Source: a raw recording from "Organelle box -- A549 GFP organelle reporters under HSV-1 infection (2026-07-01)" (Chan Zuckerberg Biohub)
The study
Live A549 human lung adenocarcinoma cells, each well carrying one GFP-tagged organelle marker, are filmed uninfected or with mCherry-tagged herpes simplex virus 1 (HSV-1), as a collection of organelle reporters under infection. For this marker there are 16 infected fields (well B1) and 9 uninfected control fields (well A1).

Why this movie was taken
It is one infected field, MOI 3, well B1, not chosen for what it shows. Top left: GFP-tagged NPM1, a nucleolus marker, as a maximum projection that may not span the cells' whole depth. Top right: label-free phase reconstructed from brightfield, one plane. Bottom left: the virus's mCherry, which fills infected cells, one plane. Bottom right: Hoechst (DNA), one plane. Spinning-disk confocal, 0.351 µm per pixel. Seven frames, at 0, 3, 6, 9, 12, 15 and 18 h after virus was added; cells can move, divide or detach unseen between them. Fluorescence is reduced in size, with gamma 0.7 and fixed contrast; the brightest parts can saturate. No bleaching, drift or focus correction was added. Fields of one well may overlap and are not independent replicates.

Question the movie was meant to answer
Do the NPM1 signal, the DNA stain, cell shape and the viral mCherry signal change over 18 h after virus addition, and if so when and in which cells?

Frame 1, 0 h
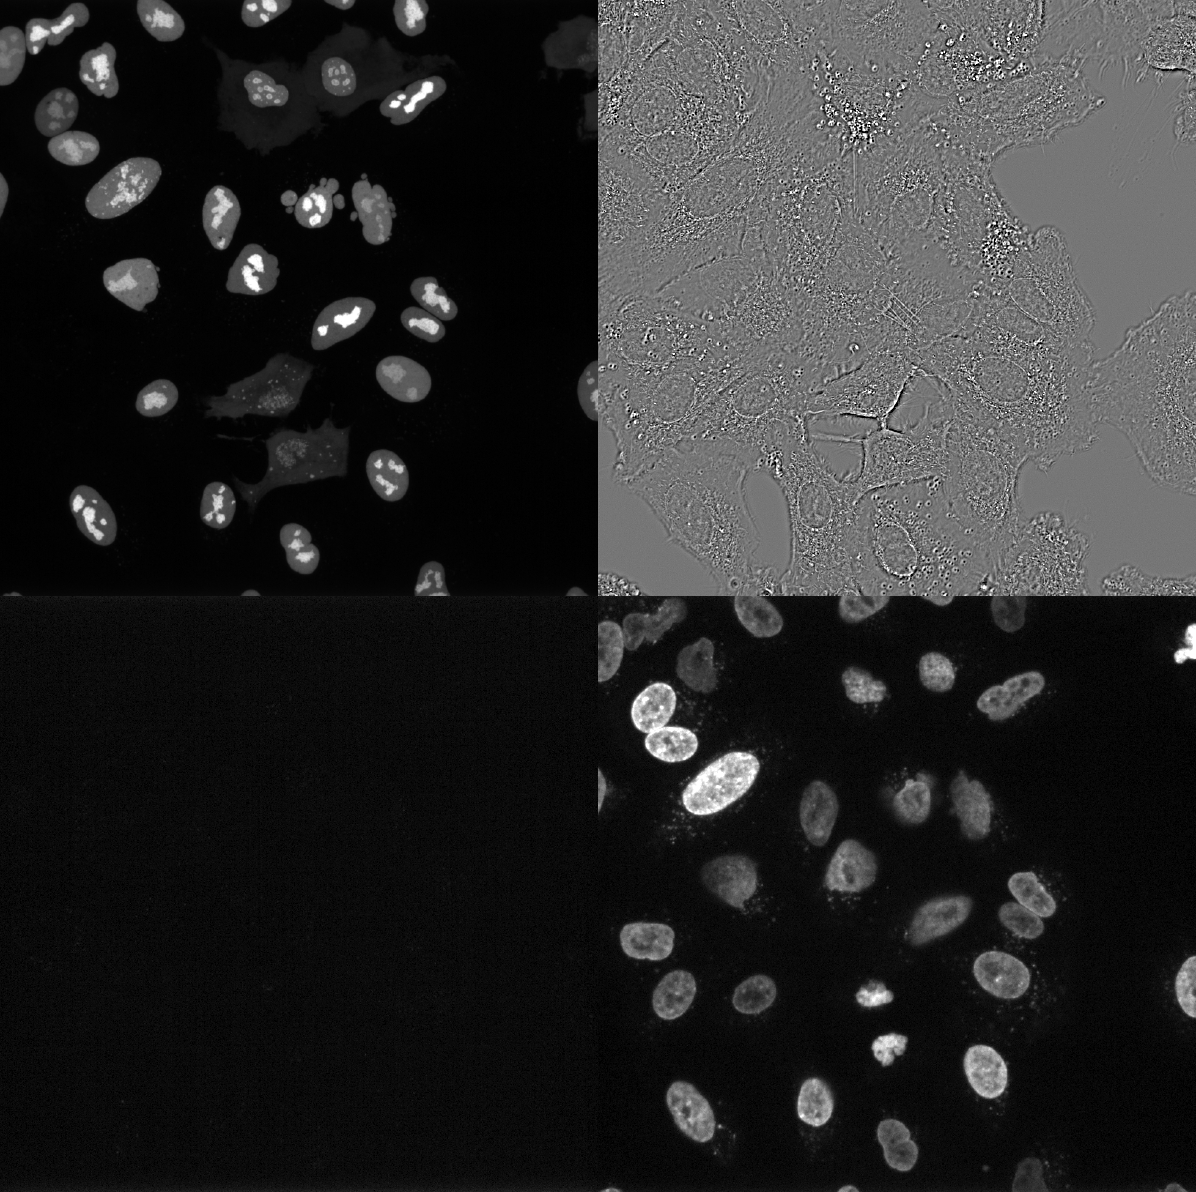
These A549 cells have just met HSV-1, and at 0 h they are still running their own ribosome production. NPM1 is a phosphoprotein that concentrates in the granular outer part of the nucleolus, where ribosomal subunits are assembled, and exchanges with a nucleoplasmic pool. Here it fills one to several irregular nucleoli per nucleus over a dimmer nucleoplasm, as expected of active nucleoli. Expression varies, and a few Hoechst-stained nuclei have no visible NPM1-GFP.

Two neighbouring cells have small, compact, lobed DNA, with NPM1 spread through the cytoplasm and into faint specks. They are probably sisters just out of mitosis, rebuilding nuclei and nucleoli. An upper pair with cytoplasmic NPM1 but several rounded nucleoli may be slightly further along, and cells cut by the right edge also combine cytoplasmic NPM1 with compact DNA. Two adjacent nuclei are fringed by NPM1-positive blebs or micronuclei, the first more strongly. Infection could not have caused this yet, and the uninfected wells contain similar nuclei, so it belongs to this cell line.

The cells are flat and spread beside open substrate, and viral mCherry is at background, so no infected cell can be identified yet. In other work, HSV-1 transcribes and replicates its DNA in the nucleus, forming compartments that push host chromatin outward and disturb nucleoli.

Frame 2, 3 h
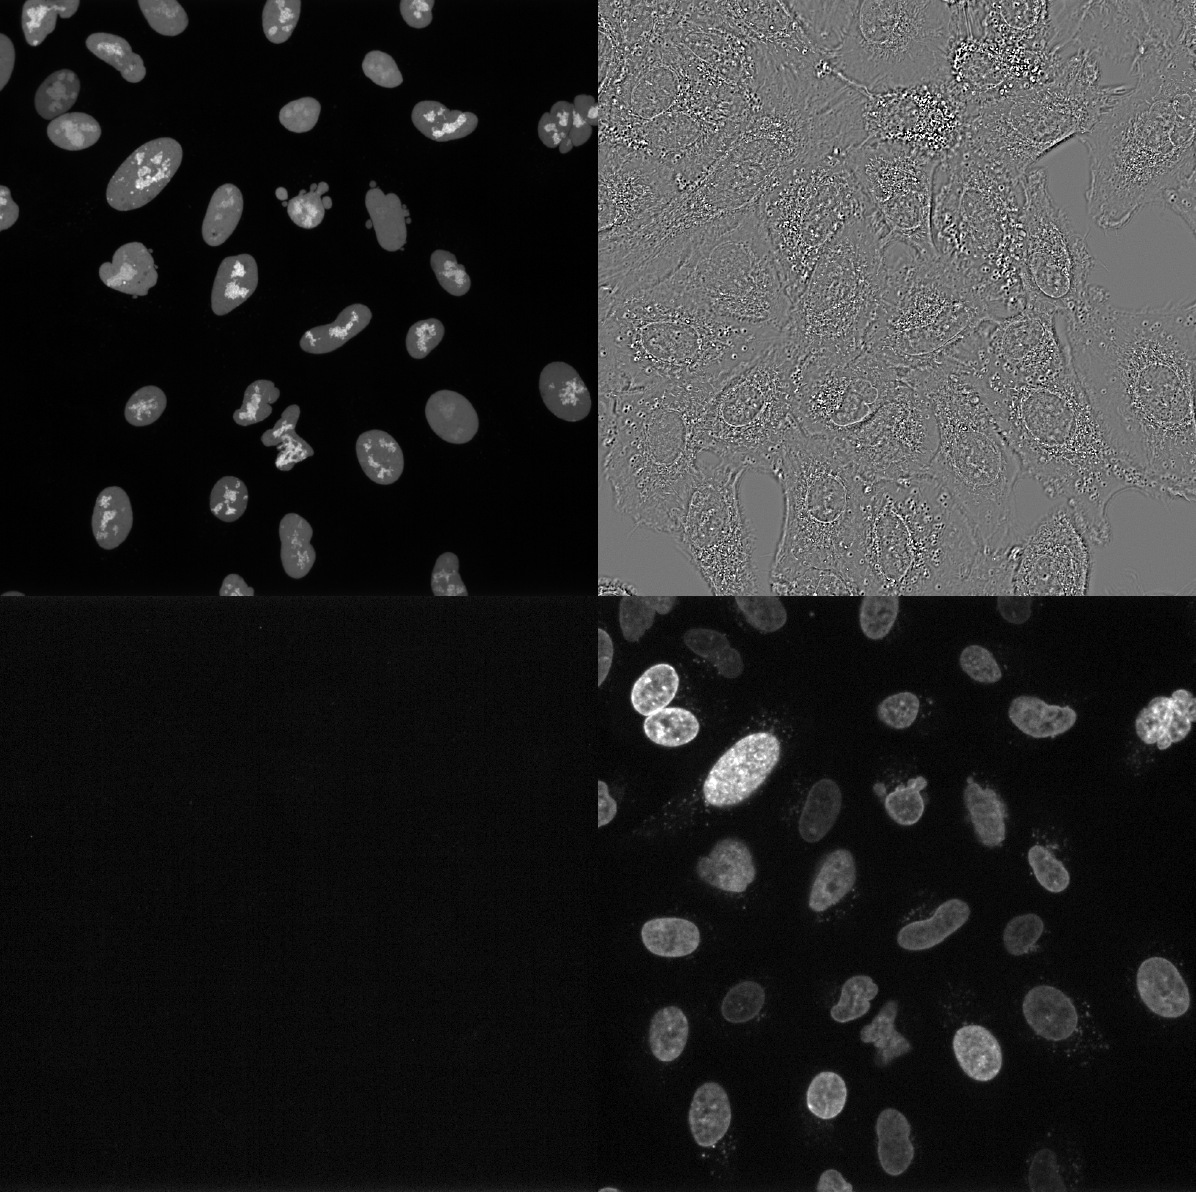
The nucleoli are loosening before viral mCherry can be detected. In many cells NPM1 has gone from smooth, bright masses to dimmer, ragged granular clusters: in the median nucleus the brightest NPM1 falls from about 3.9 to 2.9 times the nucleoplasm. In a few nuclei it is nearly even, including a large oval one that had a broad nucleolus at 0 h. NPM1 is losing its hold on the nucleolar granular region. Uninfected cells filmed with the same stain and light keep smooth, bright nucleoli at 3 h, and other infected fields of this well loosen likewise, so imaging stress is an unlikely cause. Early HSV-1 activity ahead of a visible reporter is the likelier one, although a component of the inoculum is not excluded. In other work the viral protein UL24 is enough to redistribute NPM1 (PMC3019417); whether it acts this early here is unknown.

Division is finishing normally in part. The lower sisters have decondensed their DNA into irregular nuclei and brought NPM1 back from the cytoplasm into bright nucleoli. The upper pair also cleared its cytoplasm, but its NPM1 is mostly nucleoplasmic, with weak nucleoli. Most cells remain spread, with no clear DNA margination.

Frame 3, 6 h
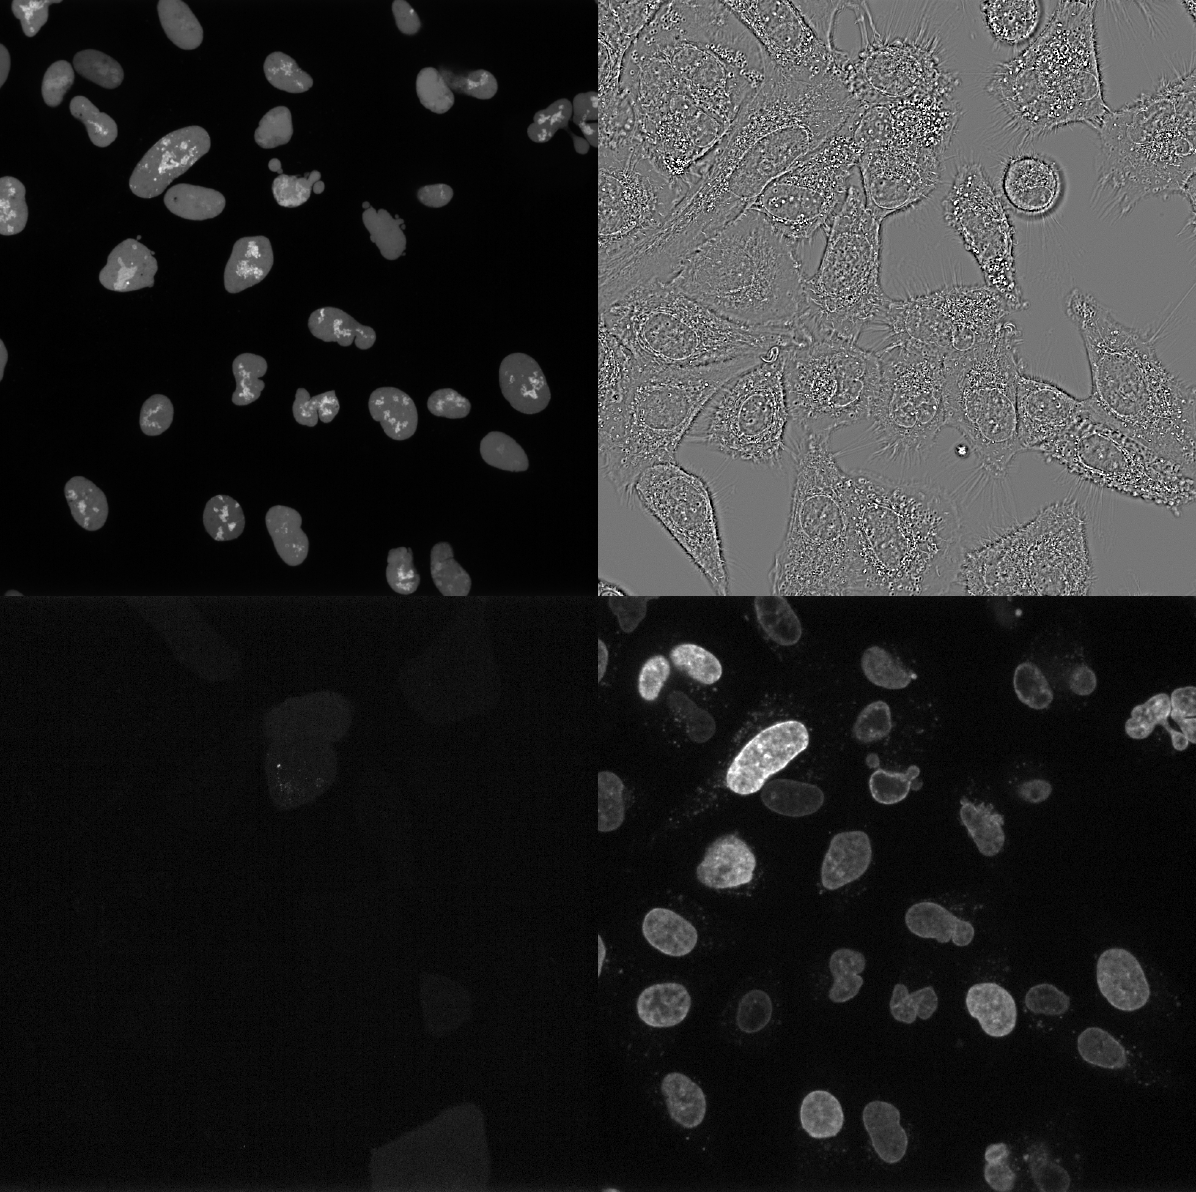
HSV-1 gene expression is now visible. Faint mCherry fills about half a dozen cells, and several of their nuclei are being reorganised. In the strongly blebbed nucleus, its upper neighbour and one near the upper edge, Hoechst has gone from filling the nucleus to a rim around a dim centre; another nucleus at the top shows a thinner rim with strands. This fits viral replication compartments growing in the interior and pushing host chromatin outward, although the viral DNA is not labelled here. The blebbed-nucleus cell already differs from the others: its mCherry gathers in bright specks, mostly on the nucleus and its blebs.

NPM1 is nearly even through most of these hollowed nuclei, but the blebbed one keeps bright patches, and a dim mCherry-positive cell lower down keeps clustered nucleoli. Some mCherry-negative nuclei also have diffuse NPM1, so NPM1 dispersal does not track the reporter cell by cell.

Many cells have pulled in their edges, leaving wider gaps crossed by retraction fibres, and two have rounded up. Retraction extends to mCherry-negative cells. Uninfected cells over the same hours keep spreading and close their gaps, so infection below detection is a better explanation than general imaging stress.

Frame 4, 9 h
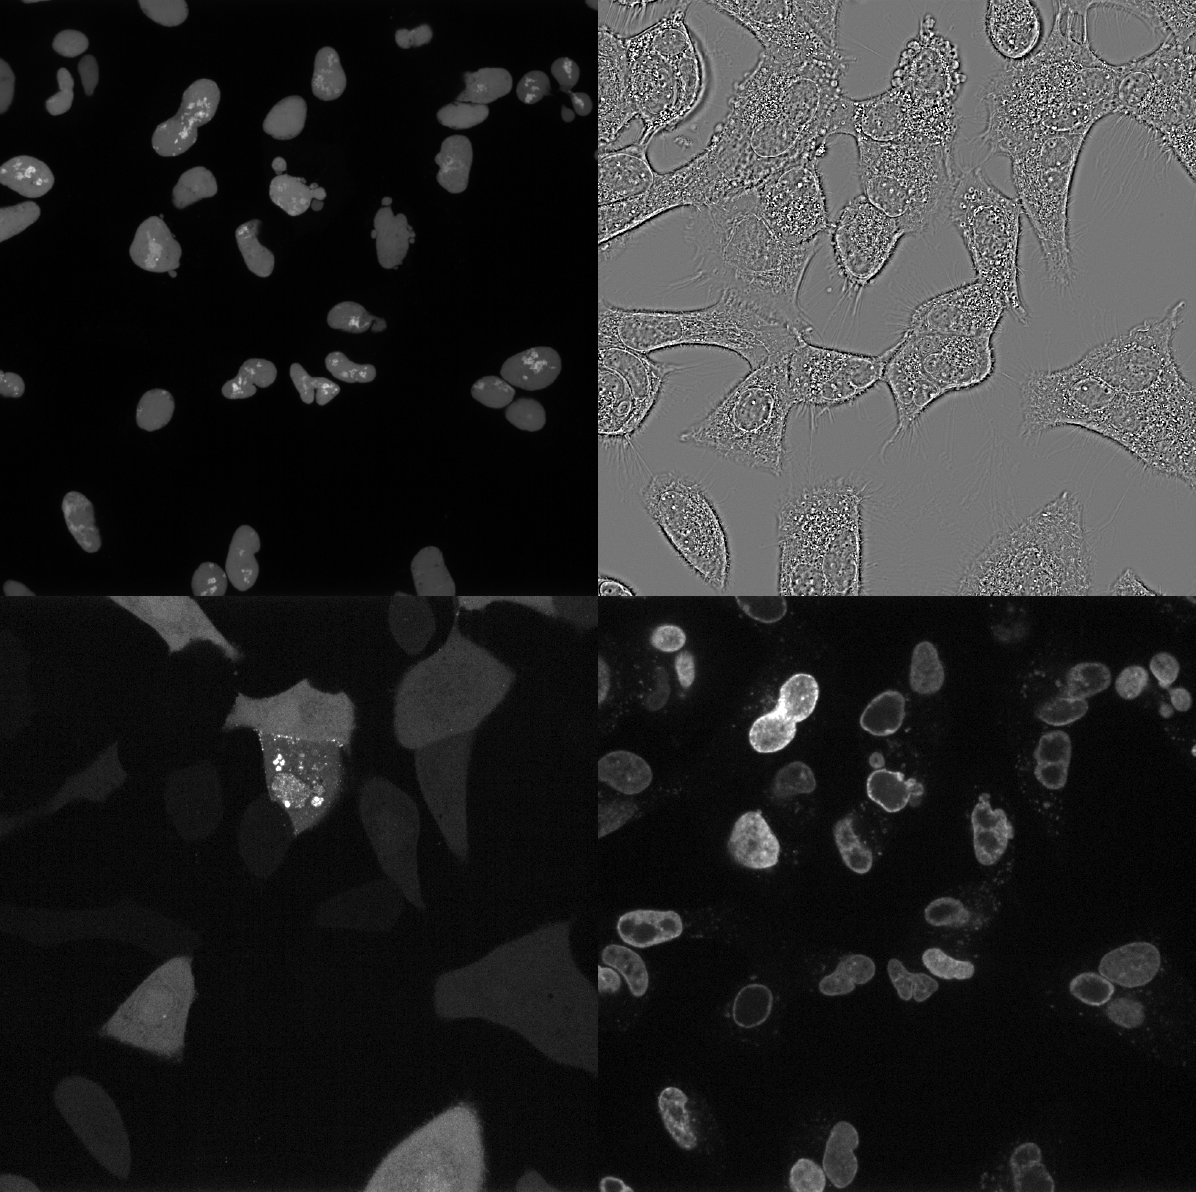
Viral gene expression and nuclear takeover have now spread through much of the field. mCherry fills more than a dozen cells, about half of the cell-covered area, and many Hoechst-stained nuclei contain single or multiple dark compartments bounded by chromatin, probably growing and merging replication compartments. One left-hand cell makes the sequence clear: clustered NPM1 and undetectable mCherry at 6 h have become strong mCherry, a thin DNA rim and almost even NPM1. Nuclei lacking visible NPM1-GFP are hollowed too, so the reporter is not required.

Elsewhere nucleoli have shrunk to small spots, including in mCherry-negative cells. Timing remains uneven: some mCherry-positive cells keep NPM1 clusters.

The blebbed-nucleus cell concentrates mCherry as grains through the nucleus, as large clumps and as dots along its neighbour's border. Most of the clumps sit on its Hoechst-stained blebs or micronuclei, so they are largely nuclear material and not free in the cytoplasm. Aggregated reporter or particle-associated mCherry could explain this; free mCherry alone would not.

Cells have retracted further, and one mCherry-negative cell is blebbing. Three nuclei on the right now share a continuous mCherry-filled outline, suggesting fusion or tightly packed cells.

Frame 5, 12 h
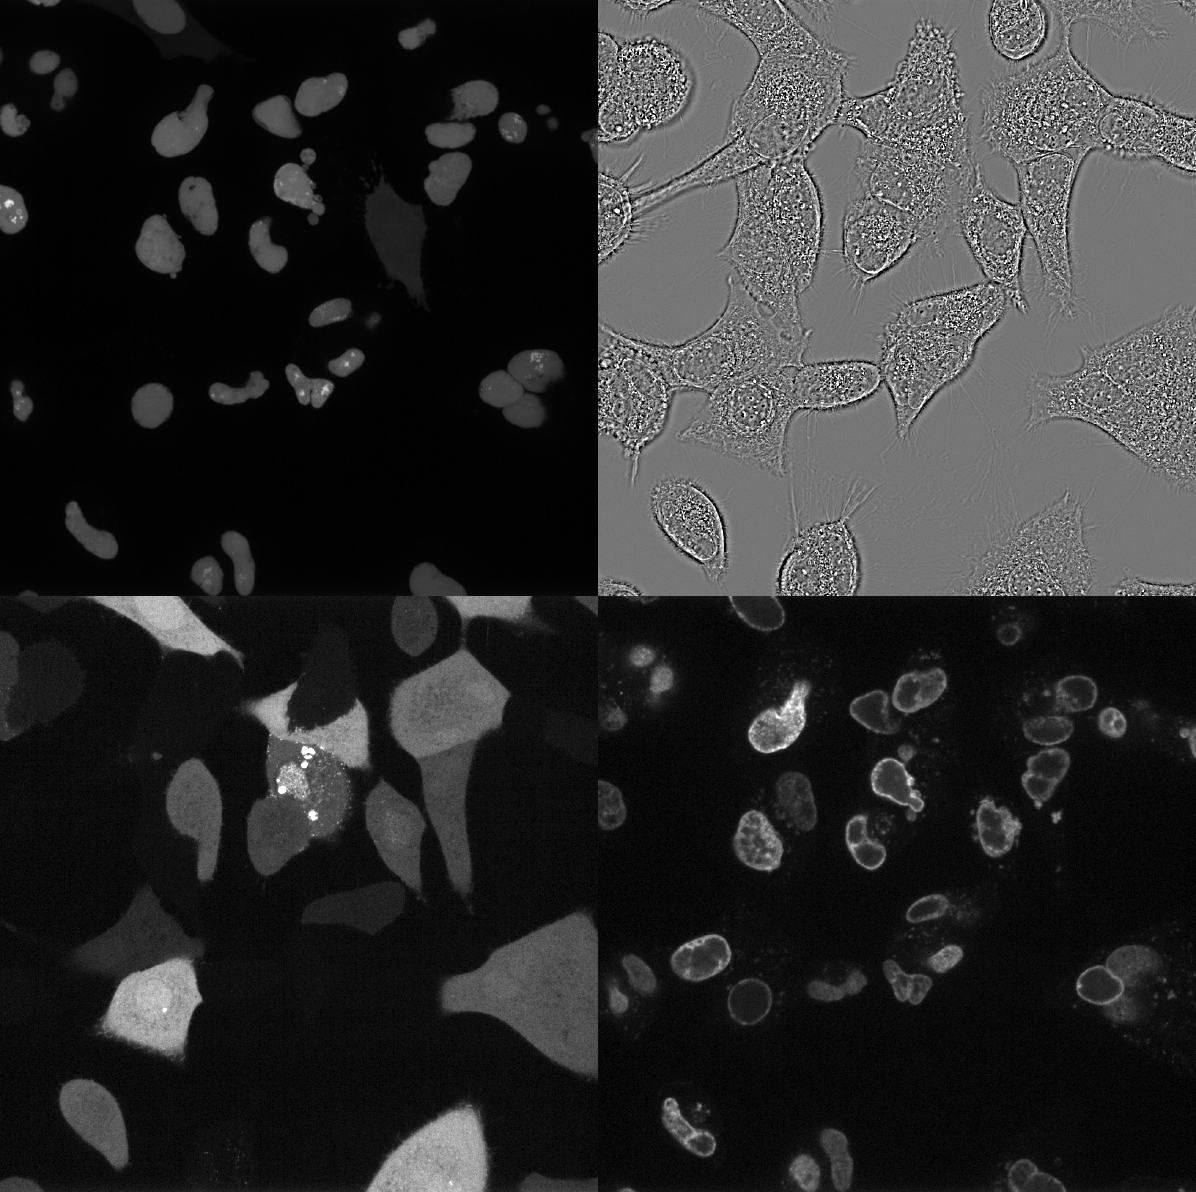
Viral gene expression is intensifying in cells already infected, and it is reaching others. mCherry has brightened in most positive cells, and more Hoechst-stained nuclei show thin chromatin rims around enlarged or merged dark interiors. NPM1 has lost more nucleolar clusters, including in the large, brightly Hoechst-stained nucleus at upper left, whose cell has little mCherry. Clusters persist in the lower sisters, whose mCherry is barely above background, in an mCherry-negative cell beside them whose DNA still fills its nucleus, and in one of the three right-hand nuclei that share an mCherry-filled outline.

The second nucleus that had blebs at 0 h has a new failure: its NPM1 now fills the whole mCherry-positive cell almost evenly. Its marginated, ragged DNA shows no mitotic condensation, so the nuclear barrier has probably ruptured or become leaky. An mCherry-bright cell at the top has weaker cytoplasmic NPM1 but still retains most of it in the nucleus.

The blebbing cell has re-spread against its bright neighbour, so its blebbing was not terminal. Its nucleus has marginated DNA despite very low mCherry, suggesting that the reporter can miss infection. A dim cell near the bottom already carries mCherry dots, so dots are no longer unique to the strongly blebbed cell.

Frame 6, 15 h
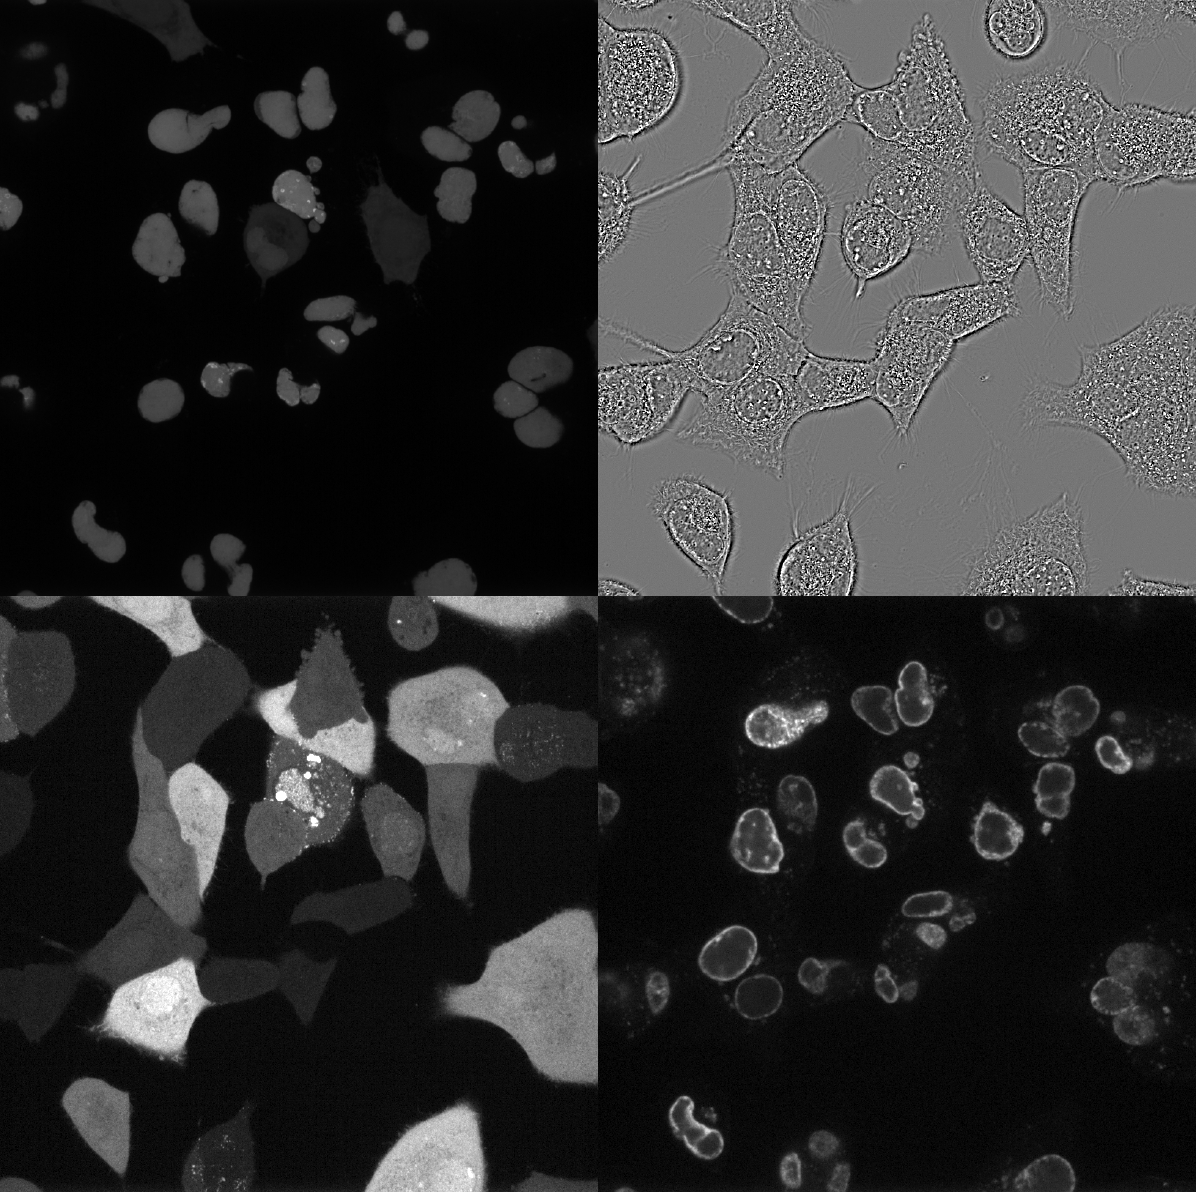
Infection has now declared itself in nearly every cell. mCherry has appeared in cells that read negative or almost so at 12 h: the upper-left cell, its elongated neighbour, the re-spread cell, a right-edge cell and, faintly, the lower sisters. Several had already dispersed NPM1 or rearranged their DNA, so in these cells the reporter lags nuclear change. That favours, without proving, infection below detection as a cause of earlier nucleolar loss. Slow first infections and spread from neighbours both remain possible.

Most remaining nucleoli are failing. The upper nucleus of the right-hand trio has lost its NPM1 clusters, and the sisters keep only small spots, with a Hoechst rim in at least one. The exception fits the pattern: the one cell between the sisters and their neighbour that is still mCherry-negative keeps NPM1 clusters and a DNA-filled nucleus.

Nuclear leakage is progressing. The top cell, which kept most NPM1 in its nucleus at 12 h, now has it equal in nucleus and cytoplasm. Another cell, beside the strongly blebbed nucleus, has begun to leak but keeps about twice as much in the nucleus, suggesting partial loss of its barrier.

Punctate mCherry has now reached the right-edge cell too and is plainer in the bottom cell. Most cells stay attached, so nuclear breakdown precedes detachment.

